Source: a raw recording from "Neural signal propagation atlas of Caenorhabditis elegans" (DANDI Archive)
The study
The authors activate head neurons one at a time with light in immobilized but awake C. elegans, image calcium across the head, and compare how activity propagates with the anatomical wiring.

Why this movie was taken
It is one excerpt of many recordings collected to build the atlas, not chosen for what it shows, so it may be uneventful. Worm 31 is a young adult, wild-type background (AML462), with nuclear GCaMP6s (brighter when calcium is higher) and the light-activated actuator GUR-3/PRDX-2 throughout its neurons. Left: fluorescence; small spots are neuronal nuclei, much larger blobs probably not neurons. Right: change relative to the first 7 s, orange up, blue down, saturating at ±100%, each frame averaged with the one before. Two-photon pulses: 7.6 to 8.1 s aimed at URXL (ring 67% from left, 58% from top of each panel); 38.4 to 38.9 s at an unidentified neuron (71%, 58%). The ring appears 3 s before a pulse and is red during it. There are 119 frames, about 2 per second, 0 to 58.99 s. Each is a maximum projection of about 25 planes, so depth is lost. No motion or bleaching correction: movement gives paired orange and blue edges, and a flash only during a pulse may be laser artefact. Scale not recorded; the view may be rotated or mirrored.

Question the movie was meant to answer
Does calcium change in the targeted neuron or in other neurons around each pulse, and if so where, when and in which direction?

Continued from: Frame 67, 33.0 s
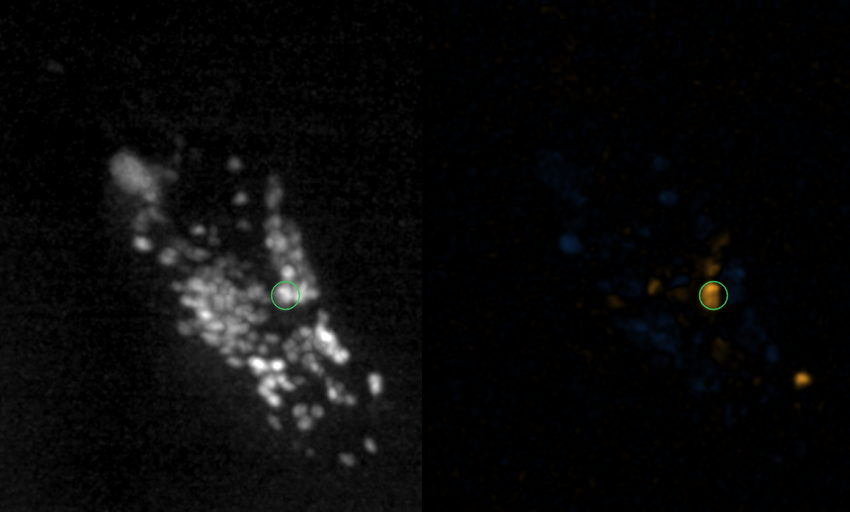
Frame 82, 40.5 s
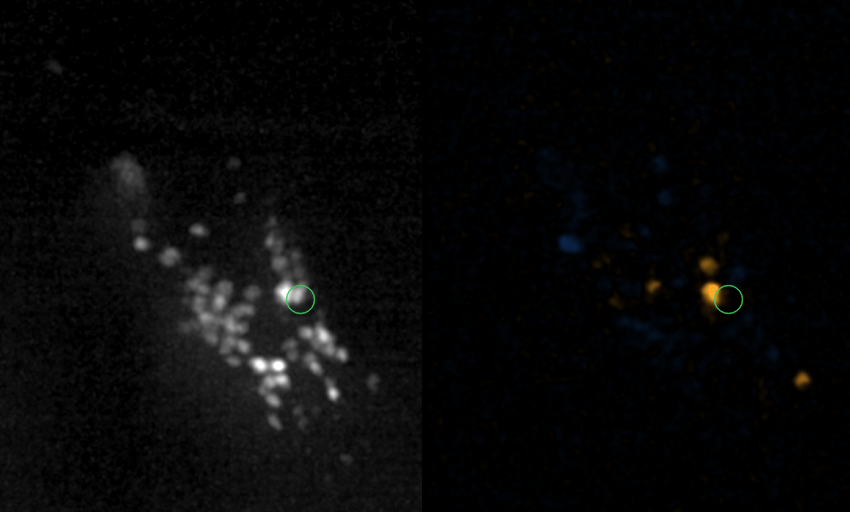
The URXL site, not the cell targeted by the second pulse, shows the clearest new calcium rise. Its signal had fallen to about 1.55 times baseline by 38.0 s, then jumped during the pulse, at 38.5 s. The glow then probably includes laser-excited fluorescence, but by 40.5 s it has mostly gone while the lobe nearer the rest of the elongated cluster stays near 2.5 times baseline. Calcium entry has therefore probably resumed there, in URXL or in a cell packed against it; the outer lobe, which led the first response, gains little that lasts.

The targeted nucleus, pressed against this site, shows little change so far. Light reaching the site directly is thus at least as plausible as transmission from the target, and a cell still partly excited might respond faster.

The neighbouring neuron gives no renewed rise and keeps declining, to about 1.3 times baseline. The stronger, compact signal beyond it is a different nucleus, which had doubled by 35 s, before the pulse. The compact nucleus across the gap, at the ganglion's edge, also peaked near 35 s. The distant neuron keeps falling, to about 2 times baseline. A nucleus near the non-neuronal body is down to about 0.6, continuing a decline that began long before this pulse, so new inhibition is unsupported.

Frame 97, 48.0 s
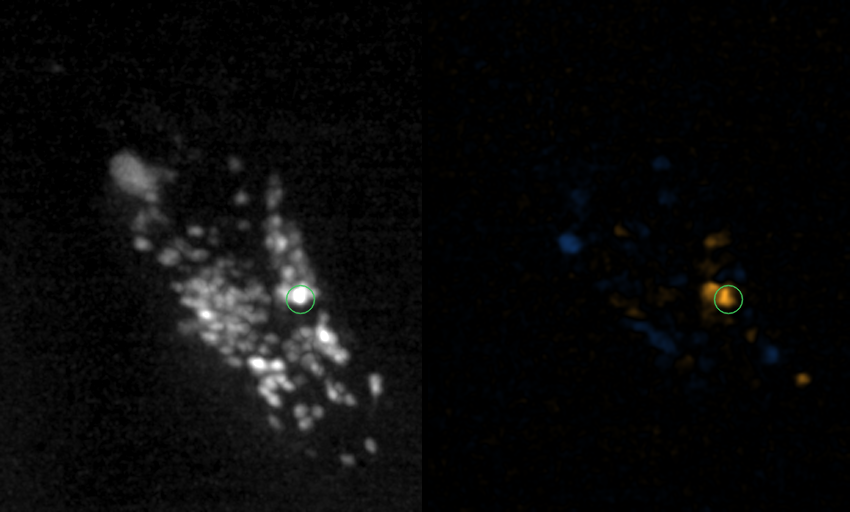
The second targeted neuron is now responding, and its calcium climbs while that of the URXL site falls. The nucleus in the target begins to rise faintly by 41.5 to 42 s, about 3 s after the pulse, strengthens through 45.5 s and is among the brightest in the head by 48.0 s. It is also clearly brighter at 45.5 s than in the matching sparse volume at 40.5 s, so sampling does not explain the rise.

The lag resembles URXL's after the first pulse, which fits delayed depolarization through GUR-3/PRDX-2 or delayed calcium entry into the nucleus. Input from the URXL site could also contribute.

The renewed rise at the URXL site has mostly subsided, from about 2.5 times baseline to 1.8. The nucleus that had doubled before this pulse, farther along the elongated cluster, falls back to about 1.3, and the compact nucleus at the ganglion's edge returns close to baseline by 46 s. The neighbouring and distant neurons go on weakening. The patch farther along the cluster fills out again from 45 s, but its nuclei overlap.

Decreases along the dense ganglion's edge, in a nucleus near the non-neuronal body and in one beyond the target are clear in dense volumes, with that body at baseline, so they are real. They were already under way before the second pulse, however, so it did not start them.

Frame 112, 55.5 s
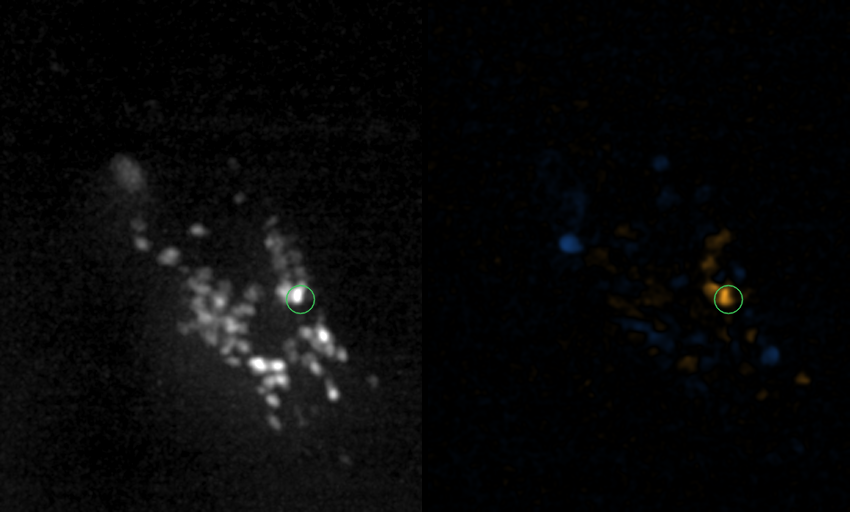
The second targeted neuron keeps its calcium high about 16 s after its pulse while the URXL site continues to clear. The target's nucleus is still among the brightest in the head. It peaks around 49 to 50 s and then eases only slightly, so calcium entry may be starting to lag behind removal. URXL's nucleus is dimmer than in the matching sparse volume at 50.5 s, so its fall is not just sampling. The two cells' diverging courses argue against one cell's fluorescence simply spilling into the other.

Farther along the elongated cluster, the patch becomes longer and fuller by 53 s and persists in both depth patterns, so weak activity there is more convincing, though coupling to either target is unproven. The neighbouring neuron beside URXL is back near baseline by 51 s. The distant neuron has weakened to about 1.4 times baseline by 54.0 s, and its further drop now is partly sampling.

Two compact nuclei, one near the non-neuronal body and one beyond the target, fall to about 0.4 and 0.6 of baseline. Most other nuclei keep their brightness in dense volumes, so general bleaching does not explain this; their calcium probably fell, through lost spontaneous drive or slow inhibition. Slippage out of focus is possible but would have to be very local.

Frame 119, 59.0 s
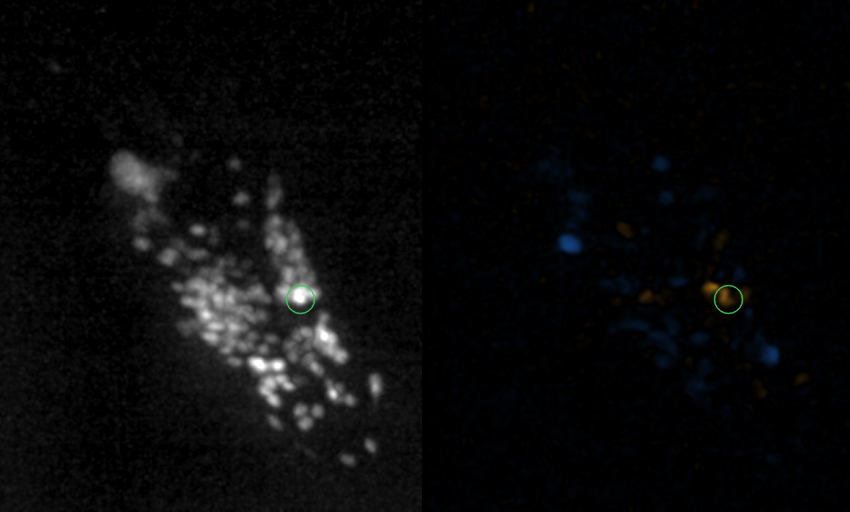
The second targeted neuron is now clearing its calcium, about 20 s after its pulse. Its strong rise holds to about 56 s and then falls. Much of the sudden drop at 57.5 s is sampling, because the sparse volumes at 57.5 and 58.5 s dim nearly every nucleus, but in dense volumes the brightest part of its nucleus also shrinks by about a third, so part of the decline is real. Its nucleus is still well above baseline, and URXL, pressed against it, keeps its weaker rise almost unchanged. Calcium entry is therefore probably falling behind removal as actuator signalling or excitability wanes.

The patch farther along the elongated cluster fades in the map over the same seconds, but mostly through sampling: in dense volumes it stays near 1.5 times baseline. The distant neuron likewise looks almost gone in the map yet holds at about 1.4 times baseline, far below its earlier peak.

The two compact nuclei stay low, at about 0.4 and 0.6 of baseline, without proof of inhibition. Overall, both targets showed delayed, prolonged rises, a few neurons changed over similar periods, and causal propagation remains unproven.

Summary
In the awake worm's head, GUR-3/PRDX-2 lets light excite a chosen neuron, and nuclear GCaMP6s reports its calcium with some delay. URXL, pulsed at 7.6 to 8.1 s, stayed near baseline until about 9.5 s and was clearly rising by 10.5 s. Signal at its site reached about twice baseline by 16 s, held until about 30 s, then slowly declined. Within the site an outer lobe led and a lobe nearer the rest of the elongated cluster followed, so two packed cells are possible. A distant neuron rose from about 12 s to a peak of 3.6 times baseline near 21 s. A neighbour in the elongated cluster rose from about 15 s and peaked near 30 s, and a nucleus at the dense ganglion's edge was active from about 25 to 45 s.

At the second pulse, the cluster-side lobe of the URXL site jumped at 38.5 s and stayed high for about 4 s. The targeted neuron pressed against it rose more slowly, from about 41.5 s, peaked around 49 to 50 s and began to decline after 56 s. The distant neuron fell to about 1.4 times baseline. Two compact nuclei ended at about 0.4 and 0.6 of baseline. Alternating depth sampling made many nuclei appear and vanish, so most of the shared brightening and dimming was not neuronal activity.

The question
This movie answers the question partly. Calcium increased in both presumed targets, each 2 to 3 s after its pulse: URXL from about 10 s (strong at 14.5 and 22.5 s) and the second target from about 41.5 s (strong at 48.0 s). A distant neuron also rose from about 12 s, clear at 14.5 through 33.0 s, and weaker rises appeared in the elongated cluster and in a few ganglion nuclei. Two nuclei fell, most at 59.0 s, but both were already falling before the second pulse. In a second worm of the dataset (rec_16073440), a URXL pulse gave the same delayed, long rise, and again one distant nucleus followed within seconds. That makes a URXL response likely and a link to the distant neuron plausible, but crowded nuclei and possible stray light leave transmission unproven. No broad wave of activity was seen.

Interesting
1. Both targets responded late and for many seconds. Slow actuator signalling, intrinsic excitability or delayed nuclear calcium could explain this; in I2 neurons the native GUR-3 response to blue light is almost immediate [PMC9521893], which points away from the receptor alone. I am fairly sure of the time course, not of the cause. Cytoplasmic GCaMP, actuator-free controls and calcium-channel mutants could separate them.

2. The distant neuron rose 1 to 2 s after URXL, and a distant nucleus did much the same in a second worm, yet it did not rise again when the URXL site jumped at 38.5 s. That jump may have been in a different packed cell, or the distant neuron may be depressed after its first response or sensitive only to large URXL changes. Its rise is convincing; its link to URXL is plausible. NeuroPAL identification, repeated URXL pulses and *unc-13* or *unc-31* mutants would test synaptic and neuropeptide routes.

3. Two nuclei, one near the non-neuronal body and one beyond the second target, fell slowly, the first from about 10 s and the second from about 30 s. The typical nucleus kept its brightness, so general bleaching is unlikely; lost tonic activity, slow inhibition or local slippage in depth remain. I am fairly sure of the fall, not of its cause. Unstimulated recordings with a calcium-insensitive reference would help.

